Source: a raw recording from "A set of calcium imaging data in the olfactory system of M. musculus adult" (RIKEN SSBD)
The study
The authors use in vivo two-photon GCaMP imaging at several levels of the adult mouse olfactory system (sensory neuron cell bodies, their axon terminals in glomeruli, mitral/tufted cells) to compare activity during nasal airflow and during odors.

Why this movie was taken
It is one trial (trial 2, field posterior3) of a series giving nasal airflow at different rates, including 50, 100, 200 and 300, to the same field; here the rate is 300, probably mL/min. It shows mitral/tufted cell dendrites in olfactory bulb glomeruli; the GCaMP variant is not recorded. Both panels show the same 509 x 509 µm field, 1.99 µm per pixel. Left: fluorescence in gray. Right: dF/F against the mean of 0-9 s, blurred 4 µm: black no change, red to yellow to white increase, blue to cyan decrease. The 104 frames are 0.429 s apart, each a 3-frame running mean, covering 0.0 to 44.2 s of a 45 s recording. Airflow times are not recorded; onset near 13 s is only inferred from sampled trials of the series, and the end is unknown. There is no motion or bleaching correction, so shifts can mimic dF/F changes. Single sniffs cannot be resolved, and fast flicker may be aliasing.

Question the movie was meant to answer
Does calcium in mitral/tufted cell dendrites change around the time of nasal airflow at this rate and, if so, where, when and in which direction?

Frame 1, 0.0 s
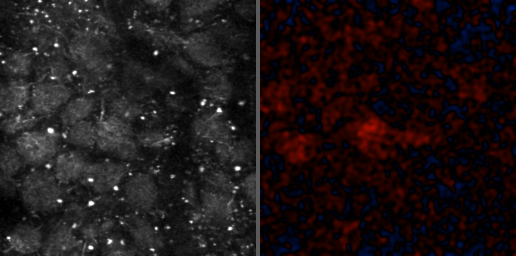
Each rounded, textured patch here is a glomerulus, where olfactory sensory neurons that express the same odorant receptor converge and release glutamate onto the apical dendritic tufts of mitral and tufted cells. GCaMP in those tufts reports calcium entering through synaptic receptors and voltage-gated channels, including during back-propagating spikes. Periglomerular and short-axon cells shape that input by inhibition, so a tuft's calcium can rise or fall. The dark gaps between patches probably hold juxtaglomerular cell bodies and vessels, and the scattered bright specks may be autofluorescent granules rather than active dendrites.

In other work, many sensory neurons respond to mechanical pressure as well as odor, and breathing alone can drive the bulb. The experiment asks whether strong nasal airflow does so here, and whether the tufts are excited or suppressed.

The bulb is now in its pre-airflow resting state, if the inferred onset is right. Much of the field is faintly above its 0–9 s mean, and two glomeruli in the middle tier, with a weaker extension beside one of them, stand out at about +10%. That glomerulus-sized excess suggests spontaneous or breathing-linked activity in particular tufts, while early bleaching or settling of the tissue could explain the faint general rise. Because the reference includes this moment, these tufts must dip below this level later in the baseline.

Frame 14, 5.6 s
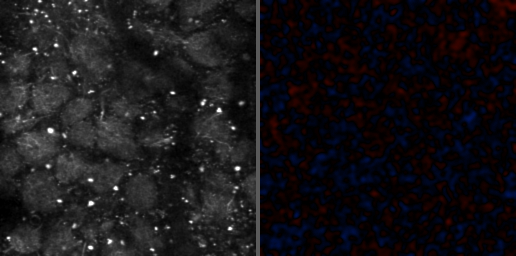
The tufts are still in baseline, and their resting calcium fluctuates separately from glomerulus to glomerulus. The broad elevation at the start is largely gone within a second. The more central of the two active glomeruli then settles to its mean, while the other brightens again alone at 1.7 s, is back down by 2.6 s, and dips slightly below its mean near 3.9 s along with a few neighbours. By 5.6 s nearly the whole field sits close to the mean.

A lone rebound confined to one glomerulus argues against bleaching or tissue shift as its cause, though either could still explain part of the initial field-wide fall. Mitral and tufted cells of one glomerulus share receptor input and are coupled, so their tufts probably rise and fall together with spontaneous or breathing-driven input. Breathing sampled too slowly could also produce such flicker. Any airflow response must outlast or exceed these brief, weak swings.

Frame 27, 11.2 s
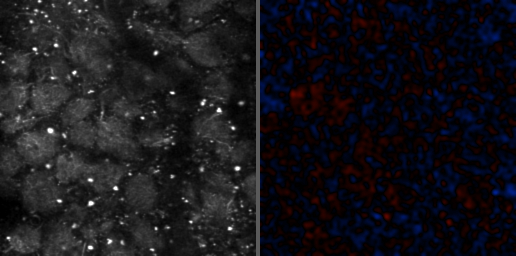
The tufts remain in what is probably pre-airflow baseline, and individual glomeruli keep swinging by roughly 5–12% on their own schedules. One glomerulus near the left edge dips below its mean at 6.4 s, is partly above it by 8.6 s, brightens across its whole tuft at 9.4 s and is back near baseline at 10.3 s. A smaller neighbour rises at 8.6–9.4 s, while the glomerulus in the lower left corner is weakly up at 6.4–7.3 s, fades, then peaks at 9.4–10.3 s and is gone by 11.2 s. Only faint elevation remains, mainly in two adjoining glomeruli.

Filling whole glomeruli with differing timing and sign fits shared input to each tuft better than bleaching or bulk tissue movement. The dip could be periglomerular inhibition or simply a lull in receptor input; the movie cannot separate them. Because spontaneous bursts can fill a glomerulus for a second or more, a single bright tuft after 13 s would not by itself show an airflow response.

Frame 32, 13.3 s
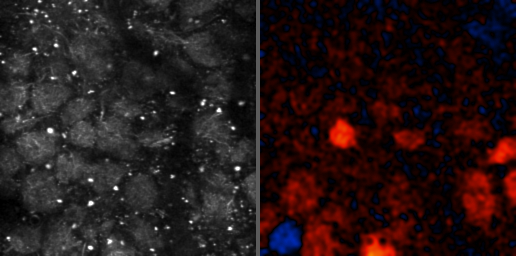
Mitral/tufted tufts in several separated glomeruli are now excited together, unlike the independently timed baseline bursts. Between 12.9 and 13.3 s, calcium rises by about 30% across a small central-left glomerulus, one at the lower edge and one at the right edge, and by 15–20% in others at lower right. Others rise more weakly, with a faint elevation between them. Repeats of this airflow start at the same moment, so the stimulus rather than a chance burst probably recruits them, and the tissue has not moved. The running mean probably blurs the true start and may understate the first amplitude.

Airflow probably drives mechanically sensitive receptor neurons, whose glutamate depolarizes the tufts; in other work, airflow activated receptor axons in about half of glomeruli, with unequal strength (PMC13116878). Trace odor or altered breathing could do the same. The uneven strength here suggests differences in receptor sensitivity or in local inhibition.

The lower-left corner glomerulus had slipped just below its mean by 11.6 s, but it now falls further, to about -14%, as its neighbours rise. In repeats it starts above its mean and turns downward at this moment, so airflow probably suppresses it. The left-edge glomerulus also dipped, but recovered before the rise.

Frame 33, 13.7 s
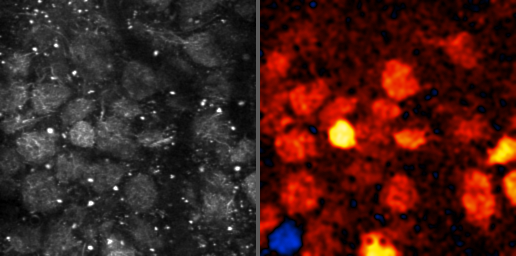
Excitation is now spreading from the few early glomeruli to much of the field. The first responders, the small central-left glomerulus and those at the lower and right edges, climb furthest, while tufts that were barely raised at 13.3 s now fill with calcium, including the upper-central and lower-central glomeruli and several on the left. The raw fluorescence of the central-left and upper-central tufts rises within unchanged outlines, so tissue shift is unlikely. Because successive frames share data, the true rise is probably steeper than it looks.

Receptor neurons of different types probably differ in their sensitivity to airflow, so weaker inputs recruit their tufts later; spread through local excitatory circuits is also possible. The faint rise between glomeruli may be out-of-focus dendrites.

The lower-left corner glomerulus does the opposite and falls further, to about -18%. It falls at this time in repeats too, so the decrease belongs to the airflow response rather than only continuing the earlier dip. Its tufts rose at 9.4–10.3 s, so they can be excited; airflow probably lowers their receptor input or recruits inhibition onto them.

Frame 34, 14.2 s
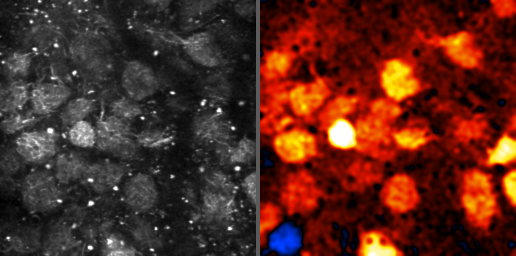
Excitation is still building, and the later-recruited tufts are now catching up with some of the first responders. Calcium climbs steeply in the upper-central, upper-right and several left-side glomeruli, while some of the early right-side tufts gain less. The central-left glomerulus still leads, but its dF/F now saturates the display. The large glomerulus beside it, at about +20% at 13.7 s, doubles across its tuft, and another appears at the upper right corner. A thin strand leaving one left-side tuft also brightens, probably a dendrite carrying calcium beyond its glomerulus.

Staggered gains suggest that each tuft integrates receptor input at its own rate; indicator kinetics and the running mean also smooth the rise. Growth is not uniform: a lower-left glomerulus rises little, perhaps because its input is weak or local inhibition already limits it. Its corner neighbour keeps losing calcium, down to about -22%, through the strongest recruitment so far, so suppression grows in step with excitation; opposite changes this close together also argue against a simple field-wide brightness change.

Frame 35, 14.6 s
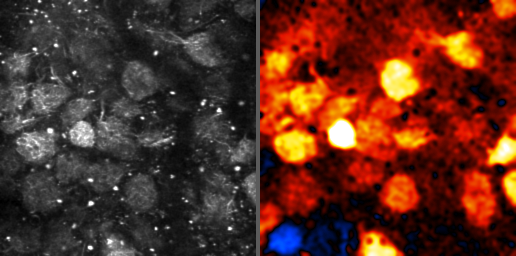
The response is now diverging: some tufts keep gaining calcium while others fade or fall below baseline. The upper-central glomerulus climbs most clearly, and several on the left and at the upper right corner rise further, but more slowly than before. Meanwhile the lower-left glomerulus that had risen little is already losing signal, and the elongated one at lower right weakens. A patch of tissue beside the suppressed corner glomerulus, which had risen by about 14% at 13.7 s, drops just below its mean, and the corner glomerulus itself reaches about -26%.

Both decreases come while neighbouring tufts are near their most active, and both recur at this time in repeats, so airflow probably causes them. The corner is suppressed from the start, whereas the patch is first excited. Periglomerular and short-axon cells driven by active glomeruli could inhibit these tufts; a fall in receptor input is as likely, because in other imaging mitral/tufted suppression usually came with reduced glutamate (PMC8059884). The lower-edge glomerulus next to the patch stays strongly active and raw outlines hold, arguing against a large shift or focus change.

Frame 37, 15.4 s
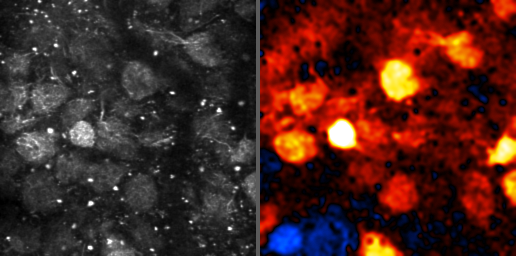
Most tufts have passed their peak and are losing calcium, but at different rates, so the response is narrowing to a few persistent glomeruli. The upper-central and right-edge tufts fade little. The lower-edge one drops by about a quarter, and the central-left one, still saturating the dF/F display, has already lost about a tenth of its rise in raw fluorescence. The upper-left and centre-right tufts fall by about half, and the weak lower-left one is almost back to its mean.

Suppression is meanwhile growing. The patch beside the corner glomerulus deepens and fills into a rounded, glomerulus-sized area, and a smaller area at the left edge also spreads below its mean. This supports a tuft-level decrease over noise, while the corner glomerulus itself barely changes.

The fading probably reflects receptor adaptation or feedback inhibition of receptor terminals, filtered by GCaMP decay; an end of airflow cannot be excluded. Persistent tufts probably keep stronger input, and lateral inhibition may push weakly driven ones down. A slight focus change could add to the general fall but would not easily explain such unequal decay.

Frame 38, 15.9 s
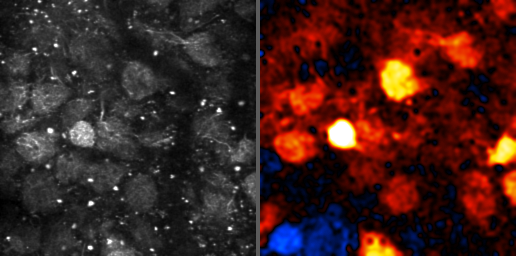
The response keeps narrowing, because the tufts differ in how long they sustain calcium as well as in how strongly they rose. The two left-side glomeruli and the upper-right one lose much of their signal, and the lower-central one fades further. The upper-central, right-edge and lower-edge tufts stay high, though each has slipped by about a tenth. The central-left one still saturates the dF/F display, but its raw fluorescence falls slowly too.

Persistence does not simply follow amplitude: the large glomerulus beside the central-left one is only modestly raised yet barely declines over this half second, and the elongated lower-right tuft holds or slightly regains signal. GCaMP decay alone should not separate tufts this way, so some probably still receive input while others undergo receptor adaptation or presynaptic inhibition. The faint signal between glomeruli also falls, as expected if it comes from dendrites of the fading population.

Suppression has nearly levelled off. The corner glomerulus and its neighbour stay below their means with little further deepening, while the weak lower-left tuft has reached about its mean. Inhibition may have reached a steady level, but reduced receptor input remains possible.

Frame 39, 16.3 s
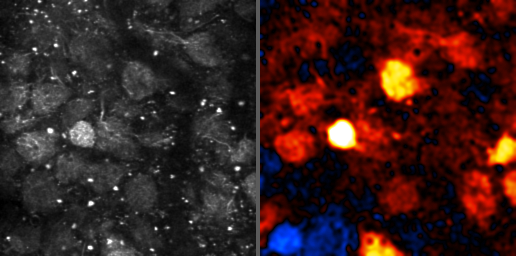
The same division among tufts continues: transient responders keep losing calcium, while a sustained set holds. The two left-side glomeruli, the upper-right one and the lower-central one all fade again, and the large glomerulus beside the central-left one now slips too, so its persistence was only relative. The upper-central and lower-edge tufts barely change, and the elongated lower-right tuft keeps its small regain, which a passive GCaMP decay would not produce. The right-edge tuft, though still strongly raised, loses about a sixth of its signal.

Continued airflow with unequal adaptation or presynaptic inhibition probably explains this better than airflow ending, though strong tufts with residual calcium could also outlast their input.

The weak lower-left glomerulus now shows scattered areas below its mean, and the suppressed patch near the corner looks slightly deeper. Both changes are near the noise, so they hint at, but do not establish, suppression spreading to weakly driven tufts.

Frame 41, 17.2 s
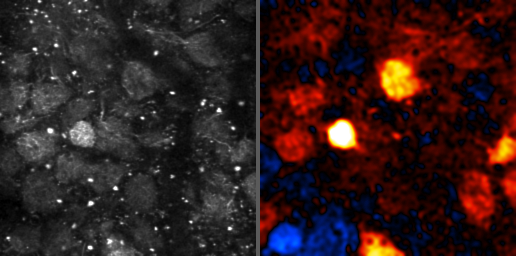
The transient tufts are now nearly spent, leaving calcium concentrated in a few sustained glomeruli. The upper-right tuft drops close to its mean, mostly after 16.7 s, while the large one beside the central-left glomerulus and the lower-central one lose most of their remaining signal earlier. That large tuft's pause before fading lasted only about half a second, so it is best read as one more transient responder whose input adapts or is cut by presynaptic inhibition of receptor terminals. The upper-central and lower-edge tufts and the elongated lower-right one fall little, so drive to these probably continues. The right-edge tuft loses about another quarter but stays well above its mean.

The weak lower-left glomerulus's scattered sub-mean areas now merge into a more continuous dip, strengthening the earlier hint that suppression reaches weakly driven tufts. A small area below the upper-right tuft also falls further. Lateral inhibition could cause both, but as the faint signal between glomeruli is fading too, loss of out-of-focus dendritic calcium or slight focus drift may contribute.

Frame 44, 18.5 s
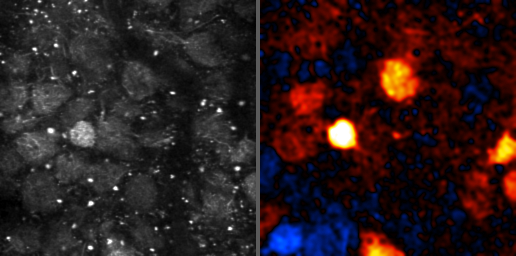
The sustained set is shrinking again. The elongated lower-right tuft loses calcium steadily and is now only weakly raised, at about +11%, and the lower-edge tuft, level for the previous two seconds, falls by about a fifth. Receptor adaptation or presynaptic inhibition probably reduces their input.

Other tufts go the opposite way. The right-edge glomerulus regains calcium, from about +58% to +72%, and of the two left-side glomeruli, which had been fading together, the lower one falls toward its mean while the upper one is slightly brighter by 18.0–18.5 s. Indicator decay alone would not do that, so some input probably continues there, from airflow or breathing. The upper-central tuft slips slowly. The central-left one still saturates the dF/F display, but its raw fluorescence has lost about a quarter of its peak rise.

Suppression near the lower-left corner persists without clear deepening, as if at a steady level. The faint signal below the field's centre settles around its mean, probably as out-of-focus dendrites quiet down, though slow focus drift could contribute.

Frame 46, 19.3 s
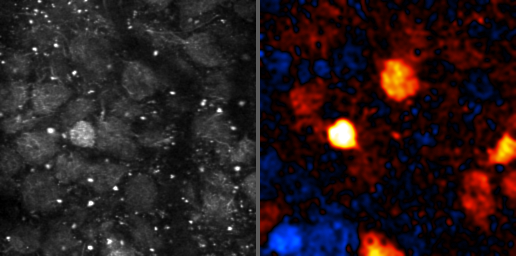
Individual tufts are still going their own way, and the elongated lower-right glomerulus now regains calcium, from about +11% to +18%, while the smaller tuft beside it at the right edge fades. Renewed calcium entry across its whole tuft means its input was not lost for good. In repeats this tuft dips and recovers at nearly the same times, so the rebound is probably part of the airflow response, or of breathing in step with it, rather than a spontaneous burst. The opposite change next door argues against a focus shift.

The upper left-side glomerulus resumes its decline, so its hold was brief, and the lower one reaches about its mean. The central-left tuft is only just dropping out of display saturation, but its raw fluorescence is about a third below its peak rise, and the upper-central one slips slightly. Both stay far above baseline and probably still receive drive.

The lower-left suppression is steady. Small areas near the upper left dip a little further, perhaps from inhibition or reduced input, though slow focus drift could do the same.

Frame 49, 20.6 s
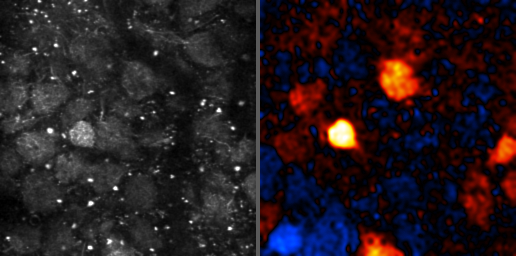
The elongated lower-right tuft's rebound was brief: its calcium holds to 19.7 s, then falls again by 20.6 s. Repeats show the same fall, so this slow waxing and waning is probably tied to the airflow or to breathing it entrains, not a chance burst. The right-edge tuft also drops, mostly by 20.2 s, then levels off. The central-left tuft's saturated core shrinks as its slow decline since 14.6 s brings it within display range, while the upper-central and lower-edge tufts change little, probably because they still receive input.

Meanwhile more tissue slips below its baseline mean. A rounded glomerulus below the field's centre, excited to nearly +50% earlier, goes faintly negative across its tuft by 20.2 s and stays there, and the weak lower-left glomerulus's dip becomes more continuous. Its left-side neighbour instead regains a trace of calcium. Lateral inhibition or reduced receptor input after adaptation could lower these tufts, but the shallow decrease also reaches the spaces between glomeruli, so slow focus drift or lost out-of-focus dendritic signal probably contributes.

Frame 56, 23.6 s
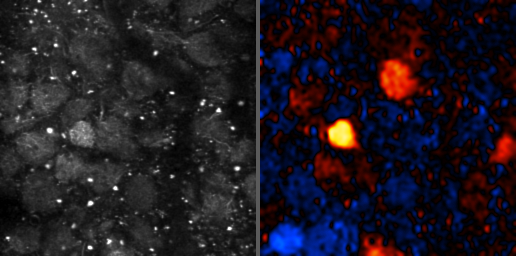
The sustained tufts are running down, and at the end of this interval several of them step down together. The central-left tuft falls below display saturation across most of its area by 22.7 s, having lost nearly half of its raw peak rise, and the upper-central one also loses calcium slowly. Receptor adaptation or feedback inhibition probably reduces their drive. Between 23.2 and 23.6 s the central-left, right-edge, lower-edge and elongated lower-right tufts all drop at once; repeats do so at the same time, so airflow has probably just ended, about 10 s after it began.

The elongated lower-right tuft rises again at 22.3–22.7 s before that drop. Its small right-edge neighbour peaks sooner, near 21.5 s, and fades as it rises. This alternation recurs at similar times in repeats, so it is probably locked to the airflow or to aliased breathing; mutual inhibition could set the offset.

By 23.6 s a glomerulus just below the central-left one newly gains calcium as the lower left-side tuft loses its last trace. Such opposite changes argue against a focus shift. The lower-left suppression persists, but shallow dips spreading between glomeruli may partly reflect slow drift.

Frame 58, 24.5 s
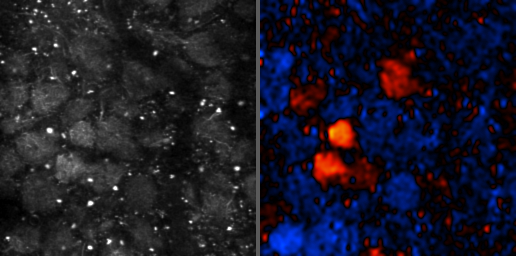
The tufts that had outlasted the others now lose calcium together, and faster than in the preceding seconds. Between 23.6 and 24.5 s the central-left glomerulus drops from about +100% to +46%, the upper-central one halves, the right-edge tuft returns to about its mean and the lower-edge one nearly does. Such a shared drop in separated glomeruli is what loss of a common drive would produce. It comes at the same time in repeats, so airflow has probably ended, with GCaMP decay stretching the fall. A change in breathing at the same moment could add to it.

The glomerulus just below the central-left one instead keeps climbing, to about +36%, within an unchanged outline, and its adjoining neighbour rises weakly by 24.5 s. Every repeat shows the same rise, and so does a trial at the weakest airflow, in which the central-left tuft had already faded. That makes a spontaneous burst unlikely and fits an offset response, perhaps rebound or release from inhibition. The lower-left suppression persists, so it has not reversed with the fading excitation, but the shallow dip broadening elsewhere may include drift.

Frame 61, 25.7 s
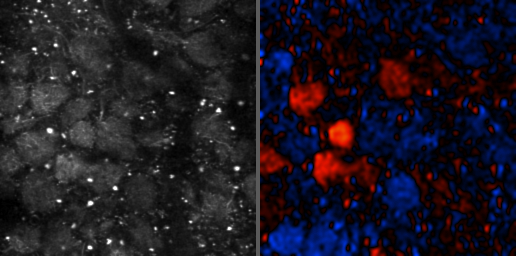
The tufts are entering an after-response now that their common drive has gone. The central-left and upper-central glomeruli stop falling by about 24.9 s and then hold, near +36% and +14%. A GCaMP tail alone would keep decaying, so some residual input probably remains.

Meanwhile the upper left-side glomerulus regains calcium steadily across its tuft from 24.5 to 25.7 s, and a left-edge one rises from near its mean to about +15%. The glomerulus just below the central-left one peaks near +39% at 24.9 s and falls to +26%, while its neighbour stays weakly raised, so its gain is transient. The left-edge rise and the one below the central-left tuft recur at these times in repeats, so they are probably offset responses, through rebound or release from inhibition, rather than spontaneous bursts.

The lower-left corner glomerulus begins to lift, from about -23% to -16%, while the patch beside it stays low and the rounded glomerulus below the field's centre stays near -12%, so inhibition has not lifted everywhere. The shallow dip around the upper-central glomerulus partly reverses to a faint rise; bleaching would not do that, though focus drift or returning out-of-focus dendritic signal could.

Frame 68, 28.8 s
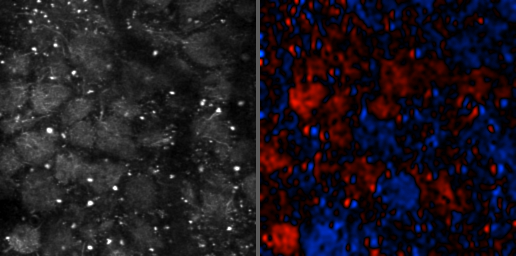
The lower-left corner glomerulus escapes its long suppression as the strongest airflow responder finally runs down. Its tufts are still below their mean at 26.2 s, reach it by about 27.5 s, then climb steeply to about +20% at 28.8 s, when raw fluorescence also brightens inside an unchanged outline. The glomerulus beside it stays suppressed, so the recovery is local. Repeats show the same recovery and overshoot within about a second or two, so a rebound from airflow-linked suppression is more likely than a chance burst like the one at 9.4–10.3 s.

The central-left tuft declines slowly to 27.9 s, then drops to almost its mean by 28.8 s. A passive GCaMP tail should slow rather than accelerate, so some input probably persisted until about 27.9 s. The upper-central tuft and the pair just below the central-left one also fade.

The upper left-side and left-edge tufts hold their regained calcium, so separate glomeruli return to rest on different schedules after the airflow.

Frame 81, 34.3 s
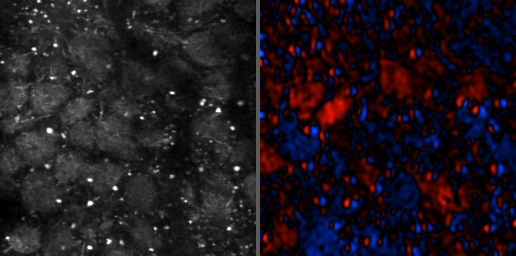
Single glomeruli now burst separately, as they did at baseline. The strongest airflow responder, the central-left tuft, shows only a small rise of about 9% near 30.0 s and then stays close to its mean. The smaller glomerulus just above it gains calcium instead at 33.9 s and fills its outline at 34.3 s, with its raw fluorescence up too. Repeats of this airflow do not show that burst at this time, so it is probably spontaneous or breathing-linked rather than a late airflow response.

The lower-left corner tuft stays high to 29.6 s, dips, peaks again at 32.6 s and is weak by 34.3 s. After its first rebound, this repetition favours spontaneous or slowly aliased breathing-linked bursts over simple release from inhibition. The upper-central tuft also peaks near 30.5–31 s, fades and partly returns.

The lower left-side glomerulus falls below its mean by 31.8 s and stays there, while the one below the field's centre partly recovers by 34.3 s. The patch beside the corner remains low; inhibition, reduced input or drift could sustain that.

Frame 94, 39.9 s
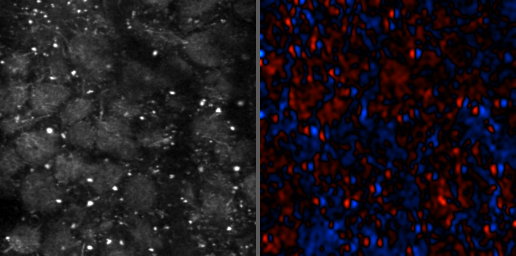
The tufts keep bursting separately, but the bursts are weaker by the end, leaving most of the field near baseline. The small glomerulus just above the central-left one holds its burst to 35.2 s, fades by 36.9 s, then regains a little by 38.2–38.6 s, while the central-left tuft itself stays at or just below its mean. The lower-left corner tuft peaks at 35.2–36.0 s, its third rise since 28 s, and declines slowly. Such repeated, offset bursts fit spontaneous or aliased breathing-linked input better than one lasting airflow drive.

The lower left-side tuft is not lastingly depressed: it returns to about its mean by 35.2 s and rises to about +13% at 37.3 s, before dipping again by 39.1 s. Several glomeruli below the central-left one also dip together at 38.2–39.1 s and mostly recover by 39.9 s. Bleaching would not reverse; shared inhibition or a lull in input could cause this, although slow focus drift might contribute. The patch beside the corner stays clearly low, and the right-edge and lower-edge tufts, strongly excited earlier, remain slightly below their means.

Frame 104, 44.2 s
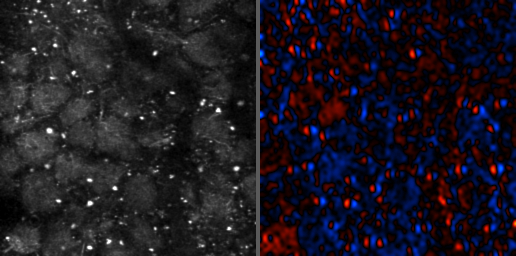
The tufts end the recording in weak, separately timed bursts, while the strongest airflow responder is quiet. The central-left tuft sits slightly below its mean throughout. The smaller glomerulus just above it is faintly raised at 40.3–41.2 s, returns to its mean by 42.1 s, then rises again at 42.9–43.3 s. The lower-left corner tuft weakens at 41.6 s and recovers, and is strongest at 44.2 s. Spontaneous or breathing-linked input probably drives both; swings of only 5–10% are no larger than those before the airflow, and with this sampling their timing may be aliased breathing.

The glomeruli below the central-left tuft, which had recovered at 39.9 s, fall below their means again from 40.8 s, and one lower neighbour, faintly raised at 39.9 s, is clearly low by 44.2 s. Inhibition or reduced input could cause this, though slow drift may add to it.

Over the trial, the clearest airflow-linked changes are the shared excitation near 13 s, the suppression of the corner glomerulus that accompanies it, and the shared fall near 23.6 s with a local offset rise.

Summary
Each glomerulus gathers axons from sensory neurons sharing one odorant receptor; their glutamate excites mitral/tufted tufts, while local interneurons can limit it. During baseline (0-12 s), single tufts burst independently by about 5-12%. Between 12.9 and 14.2 s, many separated tufts gained calcium together, led by the central-left, right-edge and lower-edge glomeruli. From about 14.6 s they diverged: several left-side, upper-right and lower-central tufts faded within seconds, while the central-left, upper-central, right-edge and lower-edge ones declined slowly. The lower-left corner glomerulus, just below its mean before onset, was driven to about -26% and held there; the patch beside it rose briefly, then fell to about -10%. Sustained tufts dropped together at 23.6-24.5 s, probably because airflow ended, while a glomerulus just below the central-left one and one at the left edge rose. The corner glomerulus rebounded above its mean by 28 s. Weak independent bursts then returned, including in the glomerulus just above the central-left one, while the central-left tuft itself stayed near or below its mean after about 31 s.

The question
Yes. Calcium changes around the inferred airflow onset: it rises from 12.9-13.3 s across many whole glomeruli, is widespread by 14.2 s, and is reduced to a few tufts by 17.2 s. The main direction is up; a minority falls, the corner glomerulus from onset and its neighbour from 14.6 s. Three repeats at this rate reproduce the onset, the corner's suppression and the fall at 23.6 s, so these are stimulus-locked and imply about 10 s of airflow. Single trials at rates 50 and 200 begin at the same time; at 50 the right-edge and lower-edge tufts are near baseline by 17-19 s, so stronger flow may prolong the response. Mean fluorescence shows no lasting bleaching, but the tissue slides about 2 µm by the end, mostly after 19 s, so paired opposite signals at bright granules and very shallow late changes are not reliable. Unrecorded airflow times, possible trace odor and unresolved breathing leave the cause open.

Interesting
1. Response duration differs between glomeruli: lower-central fades by 17.2 s, whereas upper-central is still raised at 24.5 s, and repeats agree. Receptor adaptation or presynaptic inhibition may differ. I am confident in the difference, not its cause; compare axon-terminal and tuft calcium in the same glomeruli, with recorded flow and GABA-B blockade.

2. Decreases take different forms: the corner falls directly; the patch rises about 14% and then falls within a second; the lower-central tuft rises to nearly +50% and lies near -11% after 24.5 s. All three recur in repeats. Lateral inhibition, or loss of tonic receptor input, could explain them; elsewhere mitral/tufted suppression usually accompanied reduced glutamate (PMC8059884). Glutamate imaging and interneuron silencing in this field would separate these.

3. A glomerulus just below the central-left one, only weakly raised at 14.2 s, climbs to +39% at 24.9 s as others fade. It does so in every repeat, and at rate 50 even though its strong neighbour had already faded, so an offset response is more likely than a spontaneous burst. Offset-responding juxtaglomerular neurons are known for odors (PMC3578271). Vary airflow duration and monitor breathing with faster imaging: the rise should follow airflow's end.

